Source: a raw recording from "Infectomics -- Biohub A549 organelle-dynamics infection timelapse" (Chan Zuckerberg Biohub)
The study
Live human lung adenocarcinoma cells (A549) carrying a fluorescent organelle reporter and a viral-infection sensor are filmed over time on a combined label-free and light-sheet microscope. With this marker the record lists six Zika virus fields (MOI 5, well B2) and six uninfected control fields (well B1).

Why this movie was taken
It is one field of a systematic collection on organelle dynamics during infection, not chosen for what it shows; it is a Zika field from well B2. Top panel: fluorescence, green = TOMM20 (mitochondria), magenta = mCherry infection sensor. From general knowledge, not the record, such sensors are anchored in the endoplasmic reticulum and move into the nucleus once the viral protease cuts them. Bottom panel: label-free phase of the same field, one plane. 66 frames, 30 min apart, 3.5 to 36 h after infection (taking the archive's 'hours post perturbation' as the first frame); 0.186 µm per pixel. Fluorescence is a projection that may not span the whole cell depth, at gamma 0.7 and fixed contrast; the brightest parts can saturate. Bleaching, drift and focus are uncorrected. Fields of one well may overlap.

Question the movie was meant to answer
Do the sensor signal, the mitochondria and the cells' appearance change over time after adding Zika virus, and if so when and in which cells?

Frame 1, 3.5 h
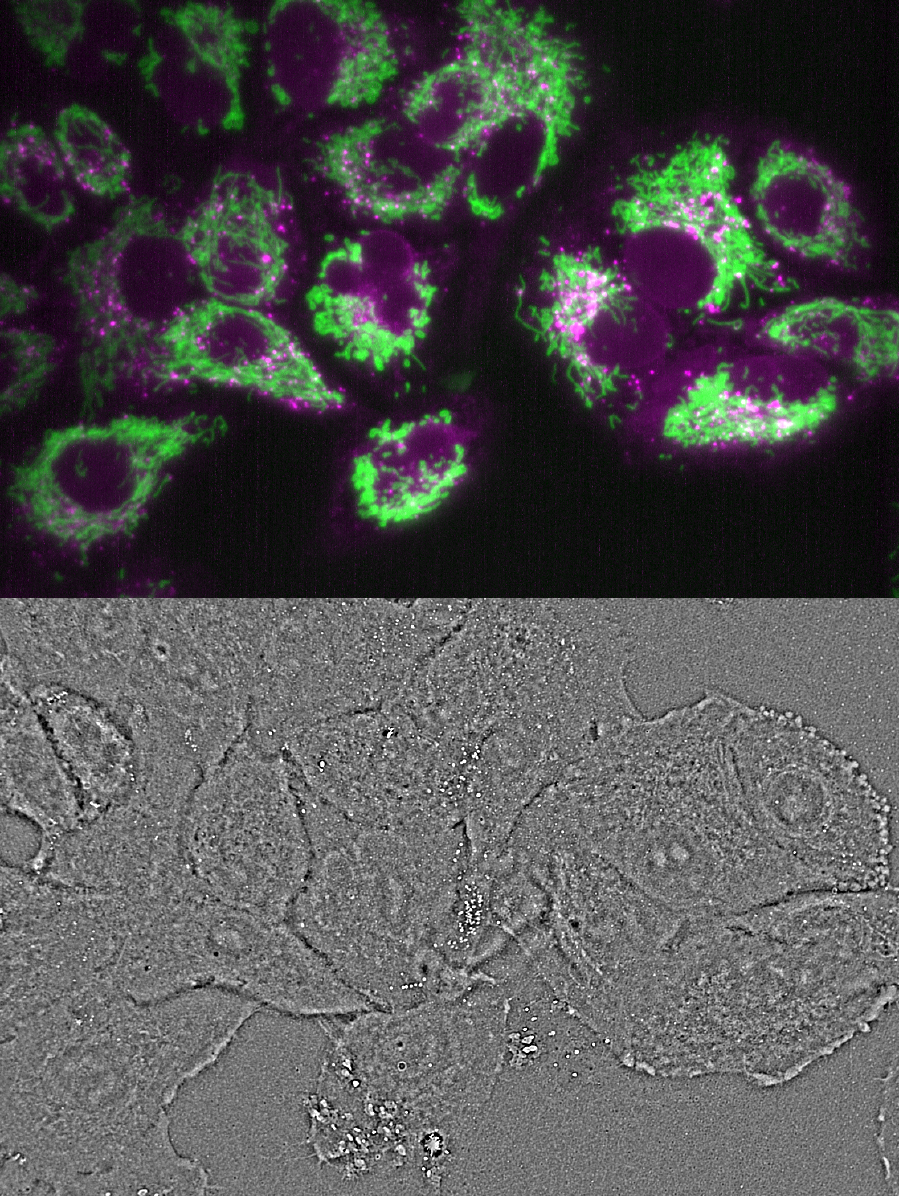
These A549 cells form a flat epithelial patch, and each one is a possible host for Zika virus. TOMM20, part of the outer-membrane import receptor, outlines the mitochondria, whose shape reflects the balance of fusion, fission and transport along microtubules. Zika translates its RNA into a polyprotein at the ER, where the viral NS2B-NS3 protease cuts it and replication compartments form. If the sensor works as such reporters usually do, the same protease would free mCherry to enter the nucleus, so a cell whose nucleus brightens is making active protease.

At 3.5 h the cells look largely healthy: they are spread and in contact, with intact margins and visible nucleoli in several. Most have long, threadlike mitochondria around the nucleus or massed on one side of it. Two central cells already have shorter, thicker mitochondria, so that form alone cannot be taken as infection. TOMM20 level also varies between cells.

The sensor is mostly in puncta among the mitochondria, perhaps lysosomes holding undegraded mCherry, over a faint diffuse pool. Many nuclei carry that dim signal and none stands out strongly, which probably represents baseline rather than cleavage this early. Later nuclear gain must be judged against each cell's own starting level.

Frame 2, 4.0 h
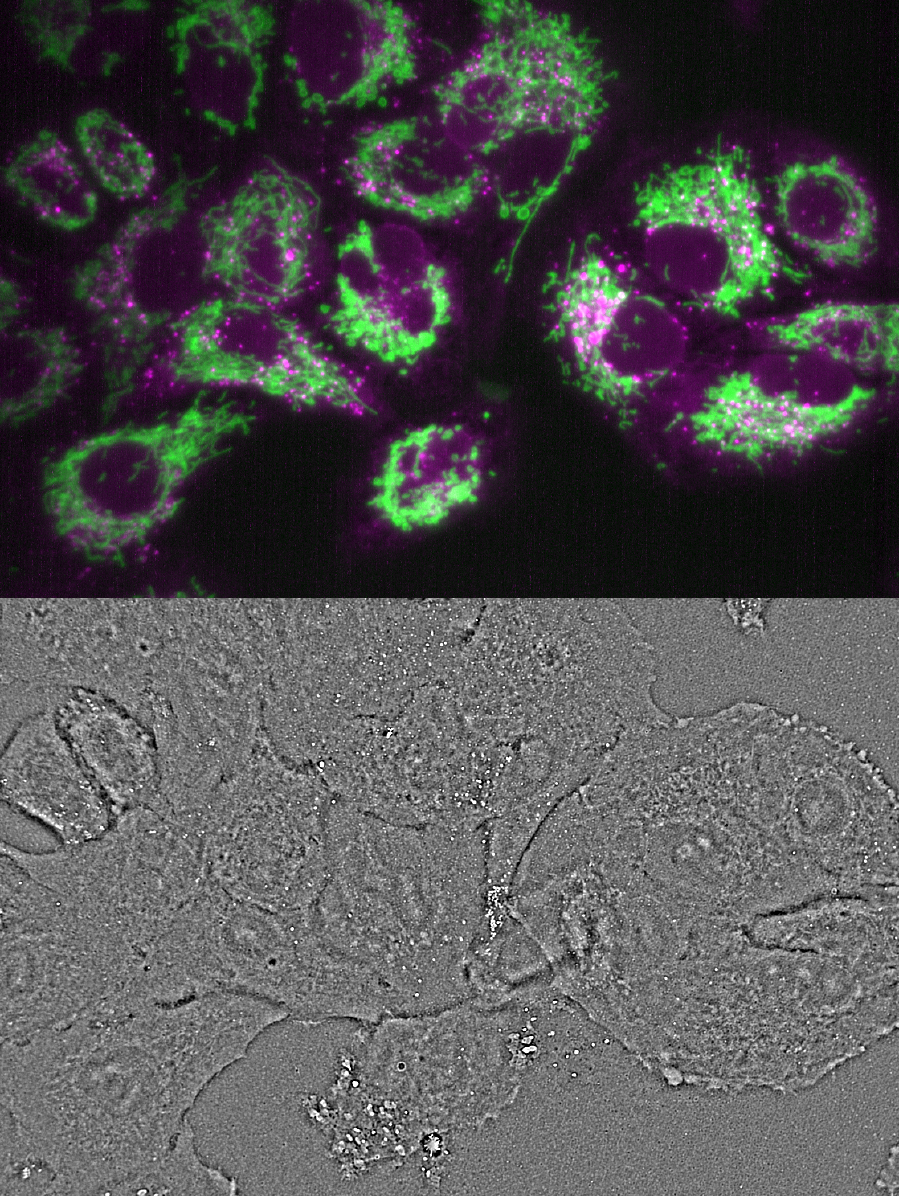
Over this half hour the cells remodel their mitochondria by ordinary transport and shape change, with no sign yet of sensor cleavage. The clearest case is the cell at the upper middle of the patch. At 3.5 h its mitochondria sat in a compact clump beside the nucleus; now a long, thin tubule runs out toward the gap between cell groups, with two ring-shaped mitochondria near its base. Motors pulling along microtubules probably drew the tubule out, while rings can form when a tubule curls or its ends fuse. In the paired cells to its right, a few short mitochondria now lie across or beside the nuclei, probably above or below them in the projection.

The two cells with thick, short mitochondria keep that form, so it is stable rather than a new response. Nuclear mCherry remains dim in every cell, and the puncta persist among the mitochondria. The cells stay spread and attached, with only modest changes at their margins.

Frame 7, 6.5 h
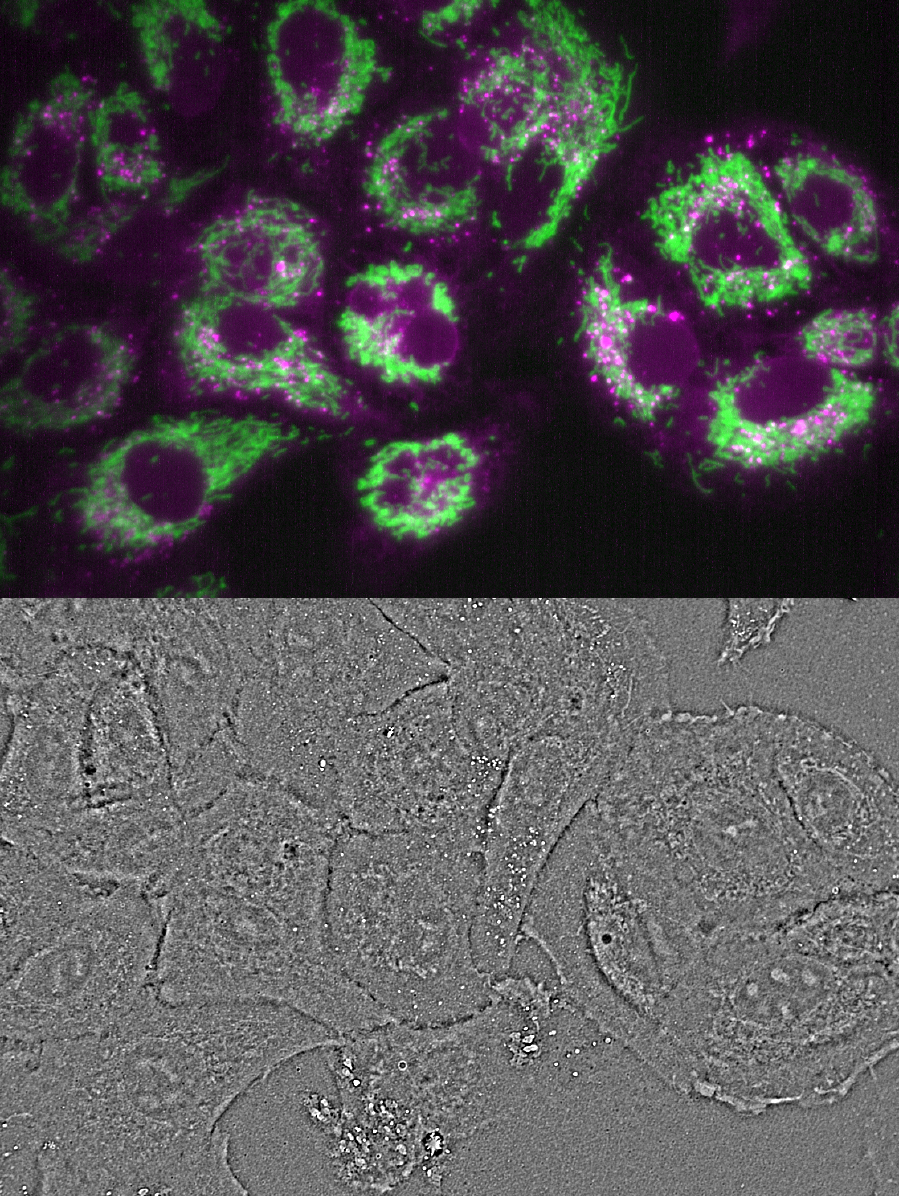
The cells continue ordinary turnover and shape change, with no sign yet of viral protease activity: each nucleus stays dim beside a largely punctate sensor. A small cell in the right-hand group probably divides. It rounds up around 5.0 h, and by 5.5 to 6.0 h two compact mitochondrial clusters lie there, the outer one partly out of view; by 6.5 h the inner one is spreading again. The compact pair on the left also flattens and widens, especially its left member, as daughters re-spreading after an earlier, unseen division would.

Mitochondria move with their cells. In the right group's upper cell, a one-sided crescent comes to encircle the nucleus by 6.0 h, probably through microtubule transport or nuclear movement. The lone tubule of the upper-middle cell shortens by 5.0 h, and its mitochondria later form a thicker tapered bundle as the cell elongates in the narrow gap. The two cells with thick mitochondria keep that form, again arguing against a new infection response.

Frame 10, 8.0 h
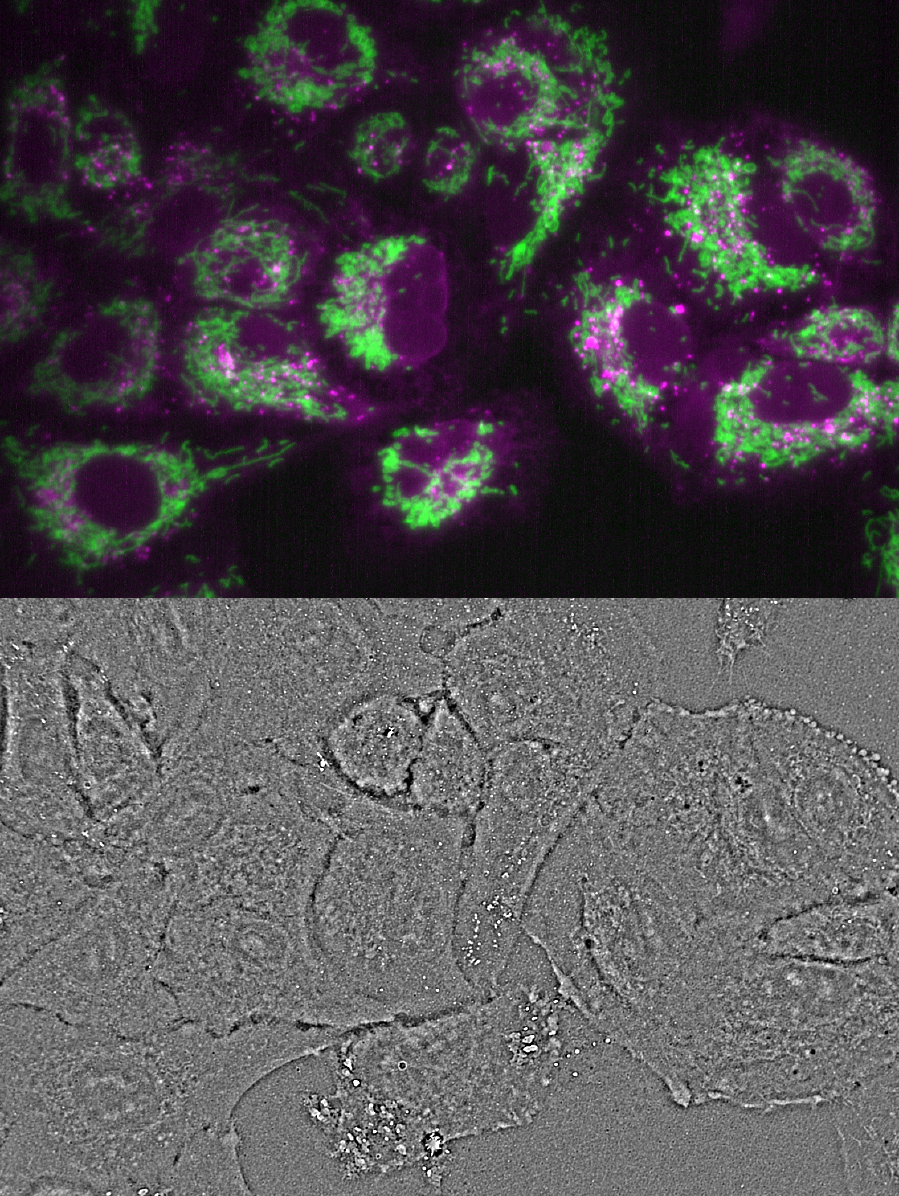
A cell just left of the tapered upper-middle cell completes mitosis, so at least this cell is still cycling at 8 h. It is flat at 7.0 h with a mitochondrial crescent, rounded at 7.5 h with mitochondria dispersed through it, and by 8.0 h a cleft separates two daughters. Each holds its own compact mitochondrial cluster, as expected when the dispersed network is shared at cytokinesis. This doesn't reveal whether the mother was infected.

Other cells reposition nuclei and mitochondria. The upper thick-mitochondria cell gathers its mitochondria on one side by 7.5 h, exposing a large, notched nucleus, or two touching nuclei. Its faint mCherry rim fits sensor in the nuclear envelope, which is continuous with the ER; exposure probably makes the nucleus look clearer, so I wouldn't call this cleavage. In the right group's upper cell, the encircling mitochondria return to a crescent, showing that this arrangement is reversible. The lower thick-mitochondria cell extends its margin into free space. No nucleus clearly gains mCherry.

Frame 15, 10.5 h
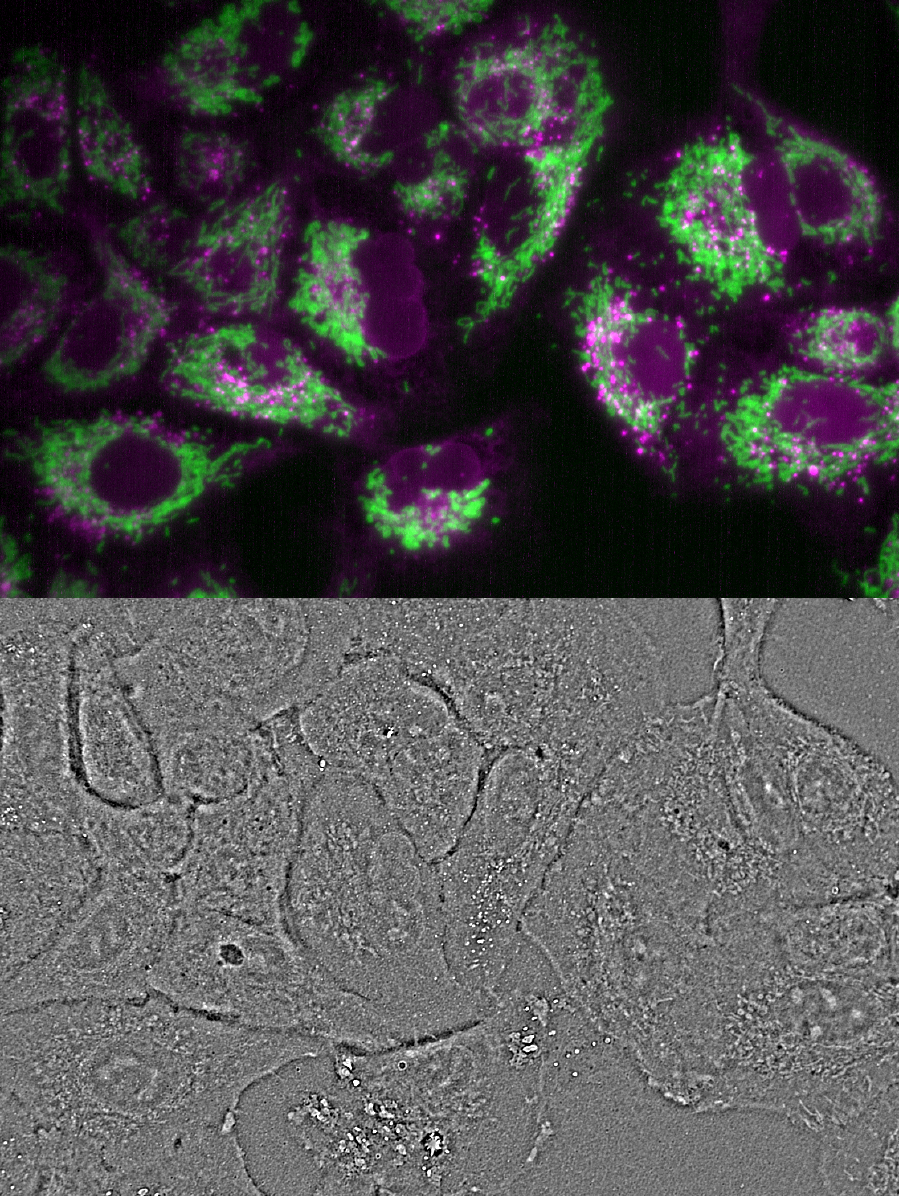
The cells keep dividing and reorganising, and none shows a convincing cleavage signal. The two daughters seen at 8.0 h re-spread by 9.5 to 10.5 h, their mitochondria opening from compact balls into clusters beside the nuclei. To their left, a dim-TOMM20 cell probably divides too: two rounded cells sit side by side at 10.0 h, and by 10.5 h they have flattened, with separate mitochondrial clusters.

The lower thick-mitochondria cell moves its mitochondria to one side from 8.5 h, uncovering a lobed nucleus like its upper counterpart's. Both may have had abnormal earlier divisions, which are common in tumour lines. A neighbour's process touches the right group's margin at 8.5 h and stays attached; the cell beneath later extends a mitochondrial strand toward it, probably along microtubules.

Nuclear mCherry looks slightly clearer in the right group's left and lower cells by 10.0 to 10.5 h. This could be early sensor release, but shifting mitochondria or focus could explain it, so it needs to persist and grow.

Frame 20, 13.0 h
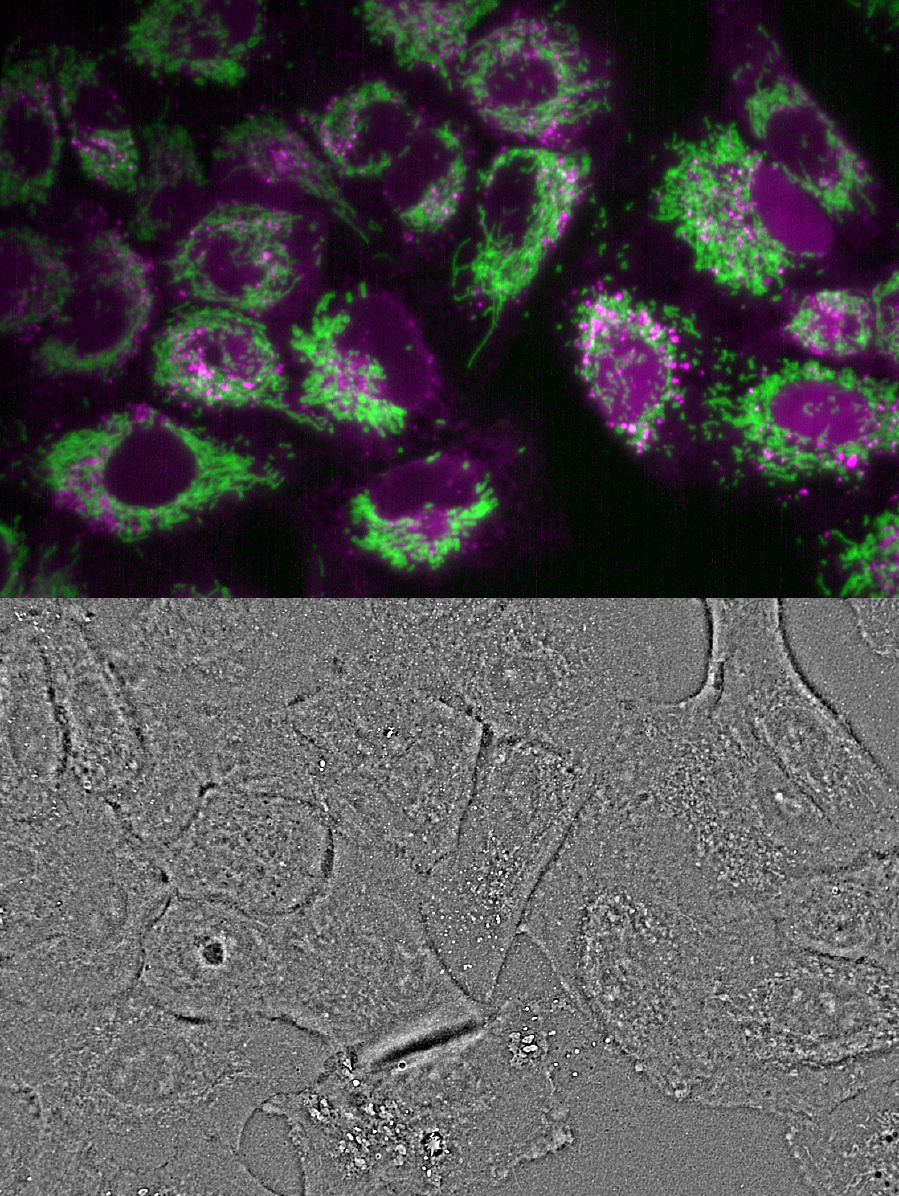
Four cells now look like the first candidates for viral protease activity. In the right-hand group the nuclear mCherry suspected at 10.5 h has persisted and grown: by 13.0 h it has roughly doubled over its 8 h level in the left and lower cells and risen by more than half in the crescent-bearing upper cell. The puncta-rich cell left of centre in the main patch follows from about 11 h, by about half, its round nucleus showing between the puncta. The lower-left cell of the main patch, with an equally exposed nucleus, stays flat, so a field-wide intensity change is unlikely. Cleaved sensor entering nuclei is the probable cause; in another cell line, a dengue sensor of this kind began to enter nuclei about 8 h after infection (PMC9640912). Puncta remain, and no common mitochondrial change accompanies the gain: the upper cell keeps its crescent while the left cell's short mitochondria surround its nucleus.

Both thick-mitochondria cells lose most of their nuclear lobing without dividing, the upper by about 11.5 h and the lower by 12.5 h. This weakens my earlier suggestions of touching nuclei or abnormal divisions; reversible nuclear deformation fits better. The tapered cell again extends a long mitochondrial tubule, showing that transport continues.

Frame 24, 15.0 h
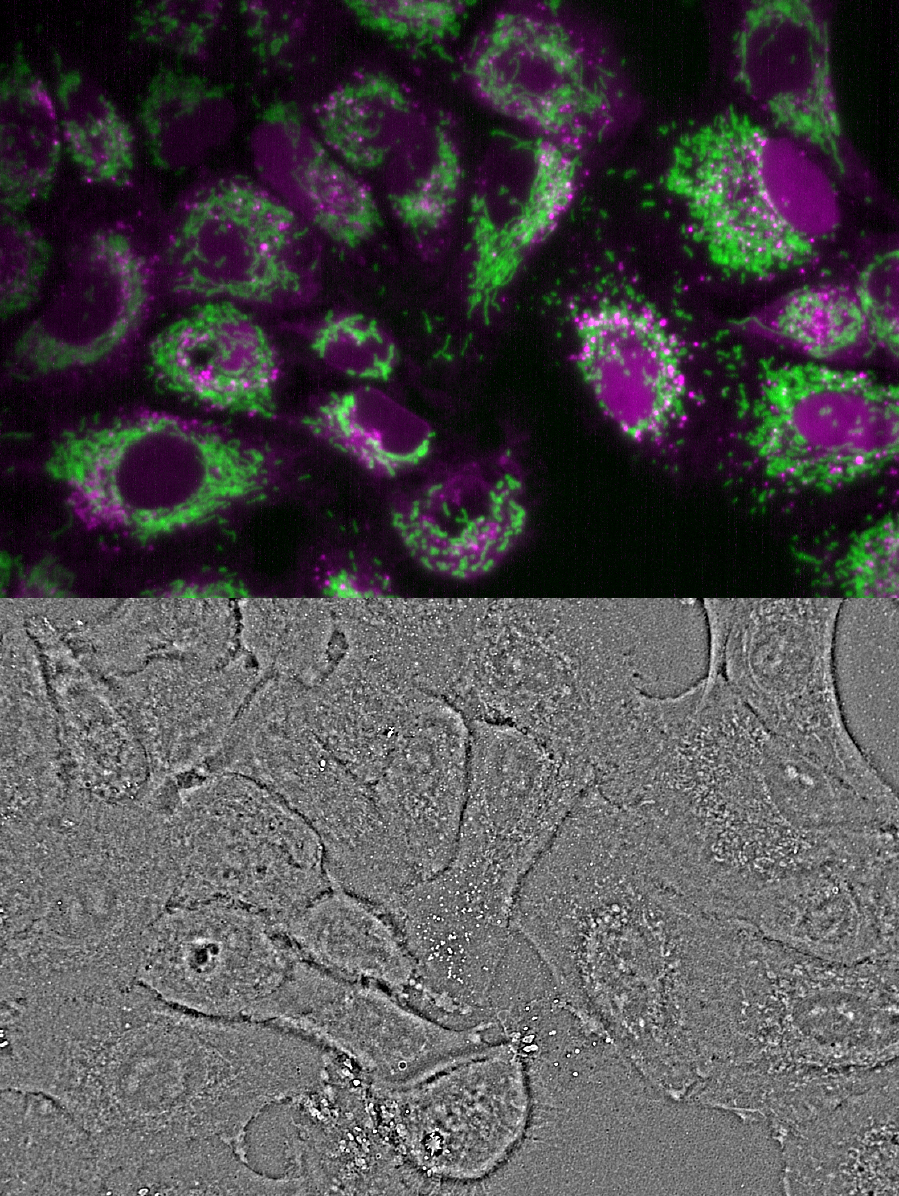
The upper thick-mitochondria cell divides, so its unusual mitochondria and nuclear shape did not stop the cell cycle. Still flat at 13.5 h, it rounds up by 14.0 h, its large nucleus no longer distinct and its mitochondria scattered, as expected once the nuclear envelope breaks down. Two daughters are separating by 14.5 h, and by 15.0 h they are spreading, each with its own share of mitochondria. Its lower counterpart has now retracted into a rounded body with fine fibres at its edge and an indistinct nucleus. It is probably entering mitosis, though contraction for another reason is possible.

The three right-hand candidates keep their nuclear mCherry, which rises further in the left and upper cells, and the puncta-rich cell's nucleus keeps climbing too, so continuing sensor cleavage gains support. A dim-TOMM20 cell in the main patch is probably a fifth: its elongated nucleus about doubles between 13.0 and 15.0 h to stand well above its neighbours, although mitochondria have also moved off it. The lower-left nucleus stays dark. Puncta persist, and the candidates' mitochondria show no collapse.

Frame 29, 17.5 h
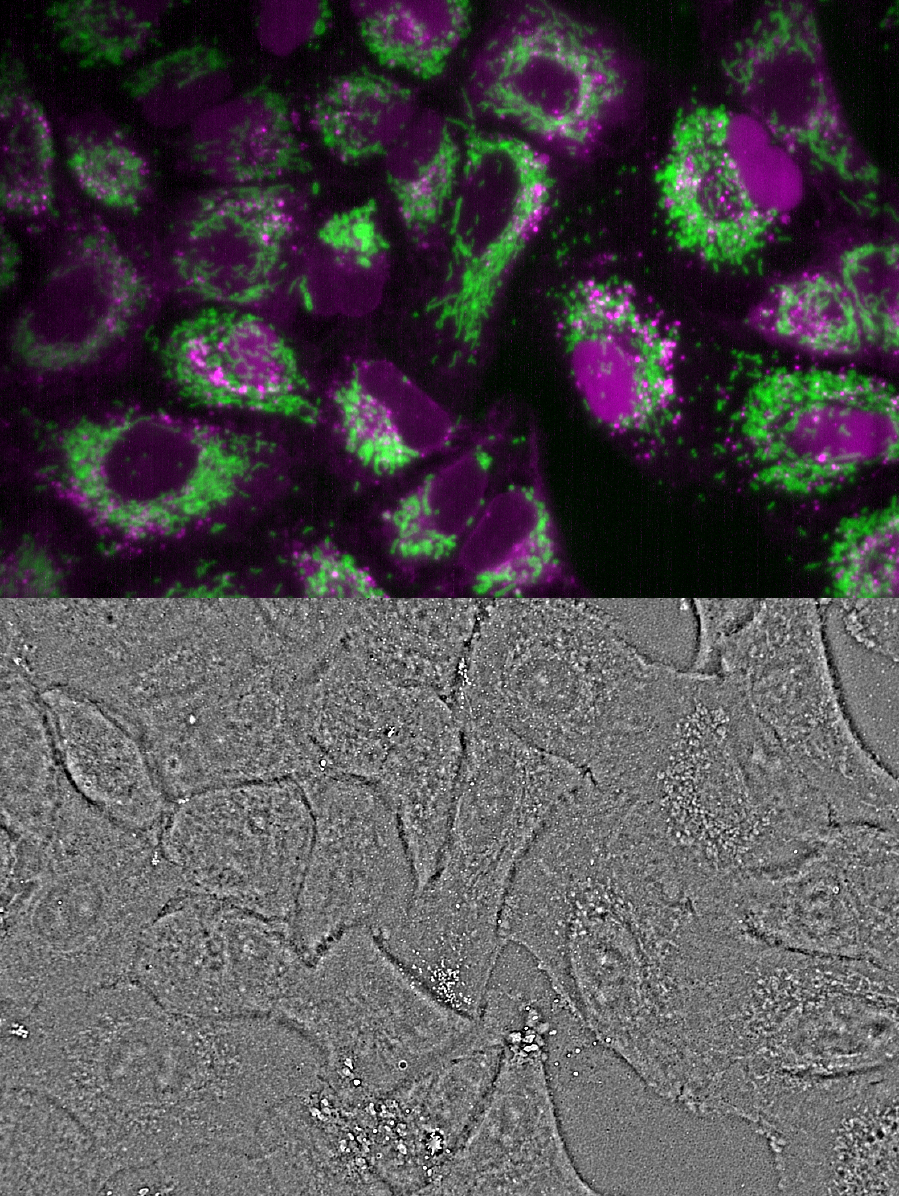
The lower thick-mitochondria cell was entering mitosis, as suspected: two daughters lie side by side by 15.5 h, and by 17.5 h they have flattened with their mitochondria gathered beside the nuclei. The upper cell's daughters also re-spread. One packs its mitochondria into a tight cluster, while the other's nuclear mCherry, fairly clear at 15.0 to 15.5 h, looks weaker as it flattens. Thicker, rounded daughters can therefore look bright without sensor cleavage.

The three right-hand candidates and the puncta-rich cell stay flat while their nuclear mCherry keeps rising, so thickness after division doesn't explain theirs, and sustained protease activity remains the best reading. Around the right-hand nuclei the organelles shift: the left cell gathers mitochondria and puncta toward one side, and the upper cell's crescent becomes a rounder mass beside a newly notched nucleus. This could be early infection remodelling or ordinary transport. The dim-TOMM20 candidate holds its gain, with only a slight dip around 16.5 to 17.0 h as its nucleus changes shape, which strengthens cleavage over mere exposure. A nucleus at the upper edge now also stands out and needs following. The lower-left nucleus remains dark.

